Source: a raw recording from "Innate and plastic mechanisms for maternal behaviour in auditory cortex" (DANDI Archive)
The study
Mouse pups away from the nest emit ultrasonic distress calls, and virgin females can learn to retrieve them while co-housed with a mother and litter. The authors imaged calcium in excitatory or inhibitory neurons of female auditory cortex during tones, pup calls and tempo-morphed calls, to ask how much call sensitivity is innate and how experience and oxytocin shape it.

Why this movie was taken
It is one of many recordings made at different stages of co-housing to compare cortical responses. Mouse NV33 (C57BL/6), a co-housed virgin tested for retrieval every 12 h, was imaged here when she had just begun to retrieve. Calls with changed intervals between syllables were played; the session name suggests versions of prototypical call 71b, but sound times and order are not stored. One grey panel shows in vivo two-photon imaging of a calcium indicator (type not recorded) in inhibitory neurons; cells brighten as calcium rises with firing. The clip lasts 58.62 s (230 frames, about 0.26 s apart), from raw frames 1066-1299 of 2020. A 5-frame (1.3 s) running mean and spatial smoothing blur brief events; contrast is fixed; motion and bleaching are uncorrected. Flickering grain is photon noise. Scale unknown; the view may be rotated or mirrored.

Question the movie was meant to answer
Do inhibitory neurons change their calcium signal while tempo-morphed pup calls are played, and if so, which cells and when?

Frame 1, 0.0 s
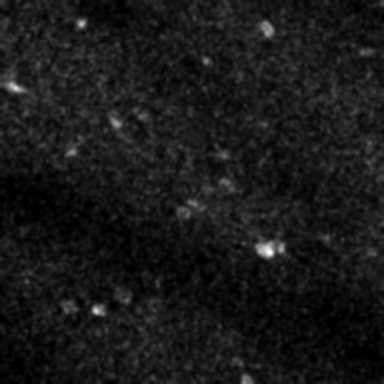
Inhibitory interneurons in the auditory cortex of NV33, a virgin female who has just begun to retrieve pups, are being watched through a calcium indicator. They are a scattered minority among unlabelled excitatory cells, which fits the sparse somata here. Sound-driven input from thalamus and neighbouring pyramidal cells makes them fire, spikes open voltage-gated calcium channels, and the indicator brightens, then fades over roughly a second as calcium is cleared. By releasing GABA they limit and time excitatory responses. In other work, pup-call learning shifts the balance of excitation and inhibition, with oxytocin helping, so calls with altered syllable intervals can probe how tightly inhibition is tuned to natural tempo.

At this moment most labelled cells are dim. Several appear as faint rings, as expected when indicator fills cytoplasm but is kept out of the nucleus. A touching cluster of somata is brightest, a few isolated cells are also bright, and one elongated soma seems to extend a thin process, probably a dendrite. The dark band crossing the tissue may be the shadow of an overlying vessel. One frame cannot separate high firing from strong indicator expression or better focus, so it serves as a reference, not proof of rest: a sound may already be playing.

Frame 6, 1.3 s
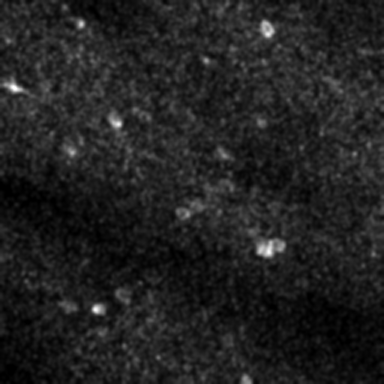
A subset of the interneurons, together with the neuropil around them, probably gains calcium in the second half of this interval. After little change until about 0.5 s, the tissue between somata brightens steadily through 1.3 s, most clearly away from the dark band. The elongated soma at the left edge, an oval soma to its right and the ringed soma near the top strengthen over the same period. Because the labelled dendrites and axons of many interneurons fill the neuropil, a shared rise there would fit a common drive, such as a call or a change in arousal; without sound times, neither can be chosen.

The response is not uniform: the oval and top somata gain more than half, the bright isolated cell below the dark band only about a fifth, and one faint cell near the centre dims. Some somata also change outline, the top one now showing a clearer ring, so a small focal shift probably contributes. The running mean makes the true onset uncertain by about a second.

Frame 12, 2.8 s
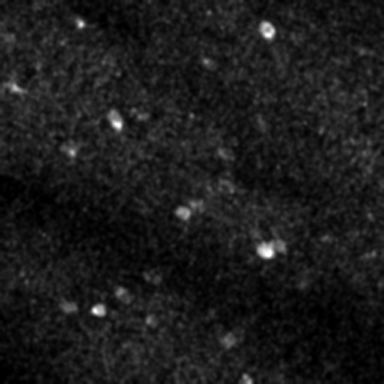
The shared calcium rise peaks and then subsides, as expected if a brief burst of common input ends and pumps and buffers clear calcium from interneuron dendrites and axons. The tissue between somata peaks at about 1.8-2.0 s, then fades to 2.8 s, and the elongated soma dims along with it. The oval soma, the ringed soma near the top and the isolated cell below the dark band keep climbing until about 2.0-2.3 s; the isolated cell has gained another third since 1.3 s, so it responds too, later than the rest. These cell bodies may have fired longer or cleared calcium more slowly than the fine processes.

Other interneurons move the opposite way: the left cell of the central pair brightens after about 2.0 s, and faint somata emerge below the dark band as the neuropil falls. Late or offset firing could do this, but the central cell changes from a ring to a filled disc, the touching cluster is reshaped and a faint upper cell fades. Tissue motion through the focal plane therefore probably explains part of these changes. The neuropil time course fits a sensory or arousal-linked transient, but cannot identify a call.

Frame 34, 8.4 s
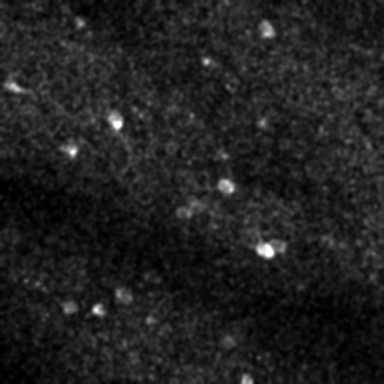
A second set of interneurons now raises calcium together, apart from the cells that led the first burst. From about 3 s the soma just above the central pair, a spot beyond the touching cluster and a faint soma deep below the dark band all brighten. The spot is high from about 4.3 to 7.4 s, the deep soma crests near 6 s, and the soma above the pair climbs in two steps from a faint ring to a peak near 7.5 s. Sustained or repeated firing, with calcium adding up faster than it is cleared, fits; repeated syllables or a change in arousal could drive it. A modest neuropil lift at about 4.3-5.4 s, with gains in the oval and elongated somata, suggests a weaker common input as well.

The left cell of the pair peaks first, at about 3.3-3.8 s, and is back to its low level by 5.4 s as its neighbour climbs. Interneurons also inhibit one another, so suppression is possible, as is simple decay after earlier firing. The small soma beside the oval cell peaks near 5.6 s, the cell below and left of the oval soma brightens from about 6.7 s, and the neuropil is rising again by 8.4 s. Somata largely hold their positions, arguing against sideways drift, but changing outlines leave axial motion possible.

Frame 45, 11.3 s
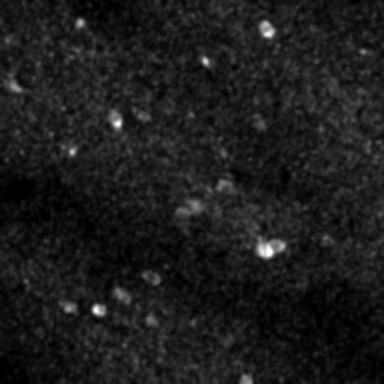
A second strong shared rise in interneuron calcium peaks at about 9.0 s. The neuropil, already climbing at 8.4 s, brightens almost as much as in the first burst and then stays on a lower plateau until about 11 s, so weaker drive may have continued. The oval soma and the cell below and left of it peak together just after the neuropil, at about 9.2 s; the right cell of the central pair doubles by 9.5 s, and the isolated cell below the dark band joins. A thin process, probably a dendrite, shows from the oval soma toward the pair. Calcium spreading into it during firing could reveal it, but so could its coming into focus.

The soma above the pair moves the opposite way, losing most of its signal by about 9.7 s. Indicator decay after firing stops would fit, but the filled disc becomes a crescent, so its earlier ramp is weaker evidence of sustained firing.

From 10.2 s the dendrite fades, faint somata emerge beside the oval cell and below the dark band, and the elongated soma becomes an arc bordering a dark round gap, perhaps an unlabelled cell. Such scattered reshaping favours axial motion over new firing.

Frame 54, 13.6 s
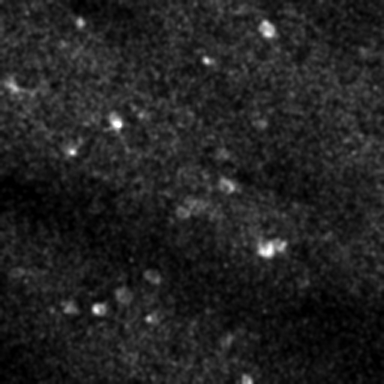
A third calcium rise probably begins among the interneurons after about 12.8 s, again with the neuropil. The oval soma and the cell below and left of it first dim until about 12.6-12.8 s, as expected when calcium is cleared between bursts, then brighten together and are still strong at 13.6 s. Because these two also rose together at about 9.0 s, they probably share an input, such as successive calls or recurring arousal.

Fine processes, probably dendrites, reappear from both somata and from the elongated cell as the neuropil brightens. Calcium entering dendrites would do this, but so would the plane tilting back into focus, since faint somata below the dark band and the touching cluster also change outline. The cell above the central pair now regains a ring, although it was fading during the previous rise; a simple return to the earlier plane is therefore less likely. The bright isolated cell below the band gains only slightly, so it shares this burst weakly at most.

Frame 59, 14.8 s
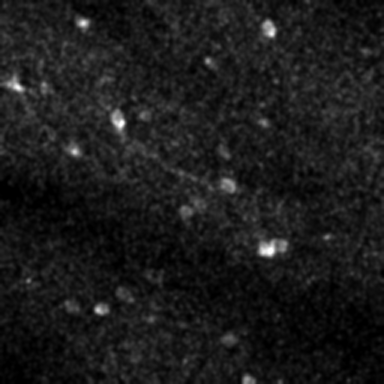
The third calcium rise ends soon after it began, and movement of the tissue then dominates. The neuropil holds until about 13.8 s and fades to 14.8 s, while the cell below and left of the oval soma dims from about 14.1 s. Decay over about a second fits pumps and buffers clearing calcium from interneurons after a short shared burst.

Focus probably accounts for much of the rest. The somata shift slightly in the same direction, and the oval soma changes from a compact bright spot to a larger profile with a dimmer upper part, probably its indicator-free nucleus entering the plane. The touching cluster separates into a filled cell and a ringed one, and two faint somata below the dark band fade as another below them rounds up.

From about 14.1 s a long, thin process, probably a dendrite, appears between the oval soma and the ringed central soma. Because it strengthens while the neuropil fades, it more likely came into focus than filled with calcium, which weakens the case for dendritic calcium entry at 13.6 s.

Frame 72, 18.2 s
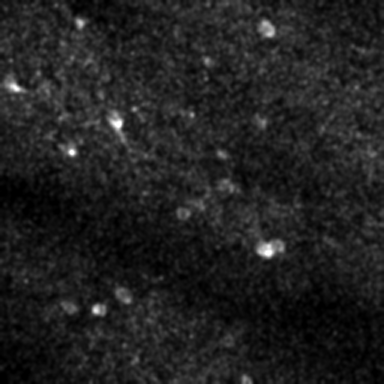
A fourth shared calcium rise probably begins at about 17.2-17.7 s and is still growing at 18.2 s. The oval soma and the cell below and left of it first dim until about 15.9-17 s, as expected while calcium is cleared, then brighten together as the neuropil lifts. This pair has now risen together three times, roughly four to five seconds apart. That strengthens the case for common input, which could be repeated sounds or recurring arousal. The isolated cell below the dark band brightens by about a third from its low near 16.4 s, so it probably shares this input.

Other interneurons follow their own course. The elongated cell climbs to a peak near 17 s, before the neuropil, and is already easing as the burst grows. The central ringed soma fades through most of the interval and does not join in.

Focus still changes too: the tissue's sideways shift peaks near 15.1 s and recedes by about 17 s. The long dendrite toward the central soma is lost by about 16 s, while the oval soma's own proximal process appears at 15.9 s, when that soma is dim, so it first came into the plane rather than filling with calcium. Its brightening at 18.2 s could add dendritic calcium.

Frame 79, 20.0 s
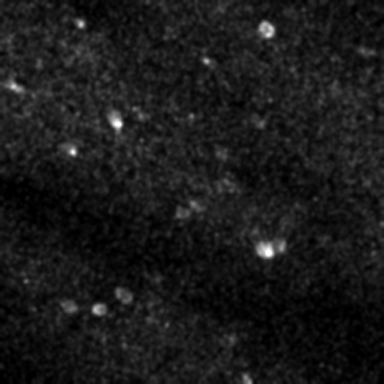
The fourth shared calcium rise crests and decays, so the interneurons have again shown a brief common burst rather than sustained firing. The neuropil stays bright from about 18.4 to 19.2 s, then fades to 20.0 s. The oval soma and the cell below and left of it fall about 0.3 s after it. Somata outlasting neuropil fits known physiology: calcium extrusion scales with membrane area, so finer neuronal compartments, with more membrane per volume, usually clear calcium faster. The isolated cell below the dark band crests with the burst, at about 18.4-18.7 s.

That difference could also explain why the oval soma's proximal dendrite fades by 19.5 s while the soma remains bright. Focus is an equally good explanation, because the top soma opens into a clear ring, the touching cluster separates and the isolated cell becomes broader as it dims. The elongated cell loses about a third of its signal through the burst, so it is not following the common drive. The right cell of the central pair strengthens from about 19.5 s as the neuropil falls, so it may be firing late or coming into the plane.

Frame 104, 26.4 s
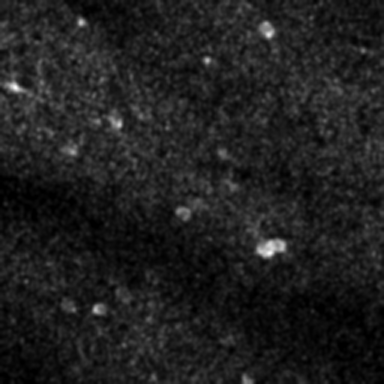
The interneurons that shared the earlier bursts stay mostly quiet for several seconds, and a new common calcium rise probably starts only near 26.4 s. The oval soma loses much of its signal by 21.0 s, and the cell below and left of it fades more slowly until about 23.5 s, as expected when firing drops and calcium is cleared. A slight neuropil lift near 22.5 s brings no gain in this pair, although a faint soma above the central group briefly doubles in brightness; the four-to-five-second spacing suggested earlier therefore does not hold as a steady rhythm. At 26.4 s the neuropil lifts, most clearly around the elongated and oval somata. The elongated cell gains about half from its low near 25 s, while the oval soma gains only slightly.

The left cell of the central pair acts alone: it brightens sharply to a peak near 24.6 s and loses most of it by 25.3 s. It keeps its ring and position, and its decay takes about a second, so a brief burst of firing is likely, though sharper focus could contribute. The right cell of the touching cluster instead strengthens and stays bright as the cluster changes outline, which fits axial motion at least as well as sustained firing.

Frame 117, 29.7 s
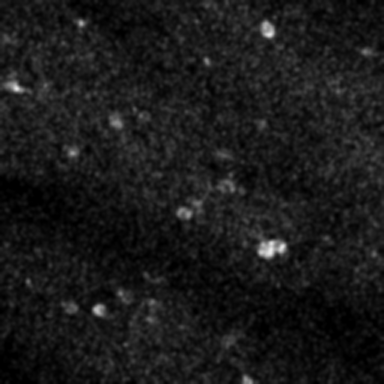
The common calcium rise that began near 26.4 s is confirmed as a fifth shared burst, and this time the elongated cell leads it. The neuropil peaks near 27.1 s and then falls through 29.7 s, as expected when common drive stops and interneuron processes clear calcium. The elongated cell climbs to one of its brightest states at about 27.4-28.4 s, outlasting the neuropil, and its process is traced furthest at 28.2 s, while the soma is brightest. Calcium filling soma and dendrite together would fit, though better focus could add to it.

The oval soma takes a weak part, peaking near 27.1 s far below its earlier bursts and fading with the neuropil. The cell below and left of it also peaks near 27.1 s, is faint by 28.7 s, then partly recovers alone at 29.7 s, so the pair's input is not wholly shared, or that cell has moved back into focus. The left cell of the central pair strengthens modestly until about 28 s. From 28.7 s, rings emerge above the central pair and beside the oval soma, and faint somata sharpen below the dark band. Their appearance together across the tissue, against falling neuropil, points to axial motion more than to late firing.

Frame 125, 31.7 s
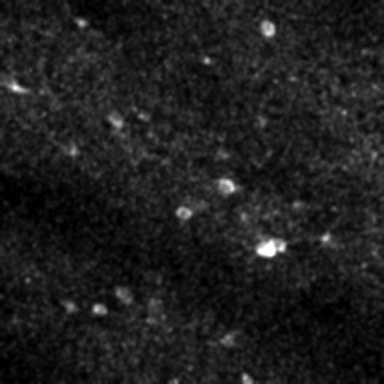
A group of interneurons near the centre probably fires over the last second or so, while the pair that led earlier bursts stays out. The spot beyond the touching cluster and the deep soma below the dark band gain first, from about 29.9 s. The left cell of the central pair then brightens to a peak near 31.5 s, the left cell of the cluster strengthens, and the soma above the pair goes from a faint ring at about 30.7 s to a bright one by 31.7 s. The spot, the deep soma and the soma above the pair also rose together after 3 s, so they probably share an input. A modest late lift in neuropil accompanies them. A call could drive this, but so could arousal.

The whole field also slips sideways and back between about 30 and 31.7 s, so the animal may have moved. Spontaneous or sound-triggered body twitches go with changed auditory-cortex activity in other work [PMC13326863], so movement and firing could have one cause. Focus contributes as well: the top soma opens into a ring and the oval soma lengthens. The left cell of the pair keeps its outline while brightening, which favours calcium there. The cell below and left of the oval soma stays weak.

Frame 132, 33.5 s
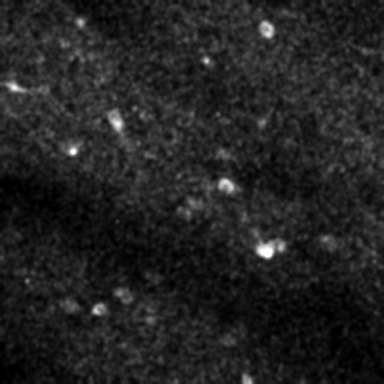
A sixth shared calcium rise probably begins among the interneurons at about 33.3-33.5 s, and the pair that led earlier bursts takes part again. The oval soma is dim until about 33.0 s, then brightens quickly as the neuropil lifts, which fits renewed common drive from a sound or arousal. The cell below and left of it starts earlier, tightening into a compact spot from about 32.3 s, so it either fires first or moves into focus before the burst. The oval soma's proximal dendrite likewise emerges by about 33.0-33.3 s, before the soma is bright, favouring focus at first.

The central group winds down at different times. The left cell of the pair loses more than half its signal between 31.7 and 33.5 s, while the soma above it climbs to a peak near 32.8 s and only then eases. Calcium clearance after a burst would fit the left cell's two-second decline, and inhibition from its neighbour is possible, though its ring also blurs. The spot beyond the touching cluster fades after about 33.0 s. The soma above the pair becomes a crescent, so axial motion also contributes.

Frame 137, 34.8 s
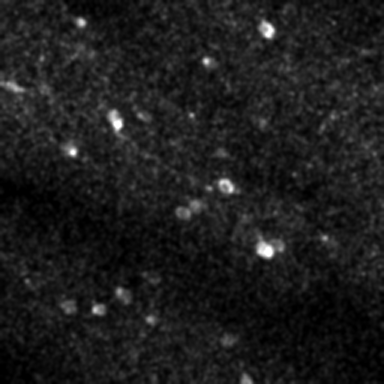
The sixth shared calcium rise is confirmed and is again brief, with interneuron somata outlasting their processes. The neuropil stays bright until about 34.3 s and falls by 34.8 s, as expected when common drive stops and thin processes clear calcium first. The oval soma climbs quickly to about 34.0-34.3 s and only begins to ease at 34.8 s. The cell below and left of it stays bright until about 34.6 s, then weakens. The elongated cell fades earlier, so it shares little of this burst.

The oval soma's long process, probably a dendrite, is traced furthest toward the central soma at about 33.8-34.3 s and retreats as the neuropil falls. This timing fits dendritic calcium better than at 14.8 s, although focus still changes: the crescent above the central pair closes into a ring, the pair's left cell regains its outline, and somata beside the oval cell and below the dark band sharpen against falling neuropil. The top soma's gain, from ring to nearly filled disc, is therefore ambiguous.

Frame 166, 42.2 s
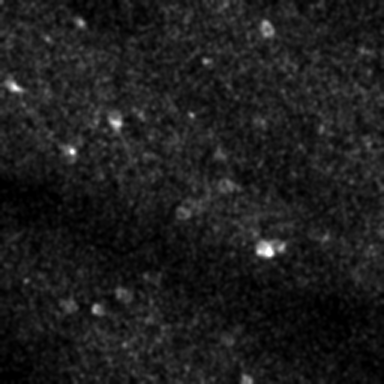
The central interneuron above the pair probably stops a bout of firing, and its calcium is cleared. It stays bright until about 36.1 s, is much fainter by 37.4 s and remains low to 42.2 s. Because it keeps its place and a recognisable ring while dimming, loss of calcium explains this better than loss of focus.

A smaller shared rise crosses the tissue meanwhile. The neuropil lifts at about 36.3-36.8 s, the cell below and left of the oval soma brightens by about half to a peak near 37.1 s, and the isolated cell below the dark band and its neighbours peak with it, while the oval soma gains little. The common drive therefore reaches different cells to different degrees from burst to burst. The left cell of the touching cluster strengthens then and again near 40 s.

The oval soma has dropped by 36.1 s and stays fairly low until it and the cell below and left of it strengthen modestly at about 41.5 s, again with a slight neuropil lift. The elongated cell brightens earlier, from about 39.7 s, so it probably has partly separate input. Focus still matters: the top soma dims into a ring, and the oval soma's lower end outshines its upper part, where its nucleus may lie.

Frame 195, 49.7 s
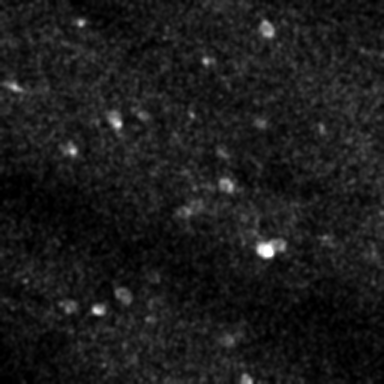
A seventh shared calcium rise crosses the interneurons at about 43.5-44.3 s, and the central interneuron above the pair then fires a strong burst near 48.4 s. The neuropil dips at 43.0 s, brightens to 44.3 s and fades by about 45.5 s. The oval soma and the cell below and left of it rise with it by more than half and are still bright at 45.1 s, when the small soma beside the oval cell flares briefly.

The central soma gains slowly from about 44.8 s, jumps between 47.1 and 48.4 s, and has lost much of its signal by 49.7 s. It keeps its place and a dark nucleus inside a bright ring, so cytoplasmic calcium explains the peak better than refocusing. The left cell of the touching cluster, the spot beyond it and the deep soma below the dark band brighten too, as near 31.7 s, which strengthens the case for an input they share, whether a call or arousal. A sideways slip of the tissue at about 46-47 s again precedes the peak. A modest neuropil lift and renewed gains in the oval soma and its partner at 48 s suggest weaker common drive.

The pair's left cell, clearly ringed at 46.1-47.1 s, fades as its neighbour peaks. Mutual inhibition could do that, but so could focus, because its outline also blurs.

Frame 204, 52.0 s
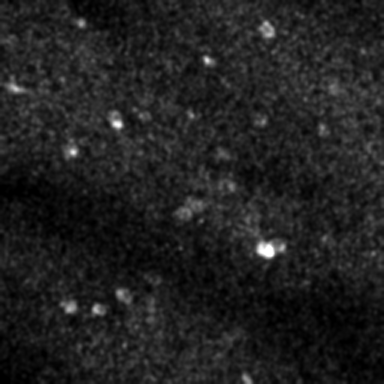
The central interneuron above the pair finishes clearing calcium from its burst, while an eighth shared rise probably starts at about 51.5 s. The central soma fades gradually to 50.7 s and is only a faint, broken ring by 52.0 s. This decline from the 48.4 s peak takes over three seconds, so some firing may have continued, or focus loss may have added to the dimming. The pair's left cell regains its ring by 50.2-50.7 s as this neighbour weakens, which fits relief from inhibition but does not demonstrate it.

The neuropil lifts between 51.2 and 52.0 s, and the oval soma's lower end and the cell below and left of it brighten with it, as in earlier bursts of common drive.

Tissue motion overlaps this start: the top soma opens into a ring, the isolated cell below the dark band dims and broadens as its left neighbour sharpens, and a faint soma deeper below the band disappears. Scattered reshaping of this kind cannot by itself brighten the whole neuropil, but it makes the gains in single somata less certain.

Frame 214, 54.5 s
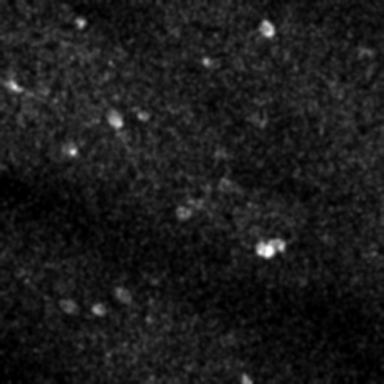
The eighth shared calcium rise is probably real, and it ends by 54.5 s as interneuron processes clear calcium. The neuropil crests near 52.2 s, dips at about 52.7-53.0 s, crests again more weakly near 53.8 s and then fades, so two closely spaced inputs are likely. The oval soma follows the same course, weakening by about 52.7 s and refilling by 53.8-54.0 s, while the cell below and left of it stays bright until about 54.0 s.

Axial motion probably accounts for much of the rest. The top soma changes from a ring to a bright, nearly filled disc by 53.8 s, the right cell of the touching cluster brightens abruptly after about 53 s, and the left cell below the dark band fades to a ring. Faint somata right of centre fade, one being lost by 53.8 s while the neuropil is still raised, which favours focus over calcium clearance. The oval soma's proximal dendrite appears at 53.8 s and persists as the neuropil falls, so refocusing explains it at least as well as calcium entry. The cell above the central pair stays faint, taking no clear part in this burst.

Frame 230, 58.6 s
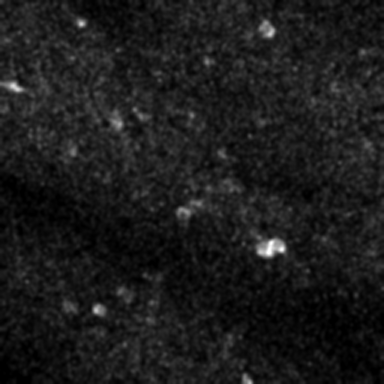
The interneuron pair that led most of the shared bursts clears calcium, and no ninth common rise is clear before the clip ends, although the neuropil edges up in the last half second. The oval soma fades steadily to about 56.6 s and stays low, a slow decline that suggests some continued firing or focus loss as well as clearance. The cell below and left of it dims by 55.8 s, partly recovers alone at 57.3-57.9 s, then is faint at 58.6 s; its broader profile during recovery leaves refocusing possible. The elongated cell stays bright, supporting partly separate drive.

The cell above the central pair regains a modest ring at 55.3-56.6 s, then fades, while the pair's left cell strengthens in the final second. Below the dark band, the isolated cell rounds up and brightens as its neighbours fade, while the top soma opens into a ring, which favours axial motion.

Overall, some interneurons probably share brief calcium bursts while others act separately, but without sound times none can be assigned to a call or tempo.

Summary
Inhibitory interneurons in auditory cortex fire when sound, local excitation or arousal drives them. Calcium then enters, the indicator brightens, and pumps and buffers return it to baseline over about a second or longer. Their GABA release limits and times excitatory responses.

In NV33, the neuropil and some somata probably shared brief calcium rises peaking near 1.8, 9.0, 13.6, 18.4-19.2, 27.1, 34.0, 44.3 and 52.2 s, with smaller lifts near 4.6, 36.3, 48.1 and 53.8 s. The spacing was irregular. The oval soma and the cell below and left of it joined most rises, while the elongated cell followed a partly separate course. A second set acted differently: the central soma above the pair, the spot beyond the touching cluster and a deep soma below the dark band brightened together at about 4-8, 31-33 and 47-49 s.

Motion is a serious confound. The field slipped sideways near 15, 30.7 and 46.5 s, and outline changes shared by separate cells show axial motion, which partly tracks the brightness of the elongated cell, the cell below and left of the oval soma, and the central soma. The main neuropil rises hardly follow these outline changes. They also scale within the shadowed band without equal gains in bright somata, which argues against stray light or a change in laser power, so calcium is their likeliest cause.

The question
The movie answers this partly. Some interneurons probably change calcium during the recording, but no change can be tied to a call or tempo because sound times and order are missing. The oval soma and the cell below and left of it are the best candidates for shared responses, most clearly at 9.2, 14.2, 19.2 and 34.3-34.6 s, compared with their dimmer state at 0.0 and 58.6 s. In another recording of the same field the two are much dimmer but again follow the neuropil. The central soma's peak at 48.4 s, against 44.8 and 49.7 s, is the clearest individual event because its ring and position persist. The isolated cell below the dark band joins several bursts, most strongly at 2.3 and 9.5 s. Uncorrected motion and the running mean leave onsets and amplitudes uncertain. Arousal remains a possible cause, and sound can itself trigger small body movements [PMC13326863], so the two may not be separable without tracking the animal.

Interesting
1. Interneurons may form at least two functional groups. The oval soma and its partner follow most neuropil rises, whereas the central soma, the spot and the deep soma rise together in three episodes, two of them just after a sideways slip of the tissue. Both groupings recur in another recording of the same field. Confidence is moderate for the groups and low for their cause. Motion-corrected volumetric imaging with subtype labels, body tracking and repeated, timed calls could test this.

2. Somata outlast the neuropil by about 0.2-0.5 s in most large bursts, as near 10, 15, 20 and 35 s, but the oval soma and its partner do not in the weak burst at 27 s. Fine compartments may clear calcium faster because they have more membrane per volume, as spines do relative to dendrites [PMC2034355], or somata may keep firing after common input ends. In striatal interneurons the neuropil signal sums the processes of many cells and also precedes individual somata [PMC6338468]. Confidence is moderate for the timing and low for the cause. Fast imaging of soma and dendrite, with simultaneous electrical recording, could separate these.

3. The central pair's left cell peaks near 3.5, 31.5 and 46.8 s and declines as the soma above it reaches its own peak one to four seconds later. It also fires alone near 24.6 s. This could reflect inhibition between interneurons or sequential drive, but focus could contribute. Confidence is low. Activating the upper cell alone while recording its neighbour, with and without GABA-receptor block, would test it.

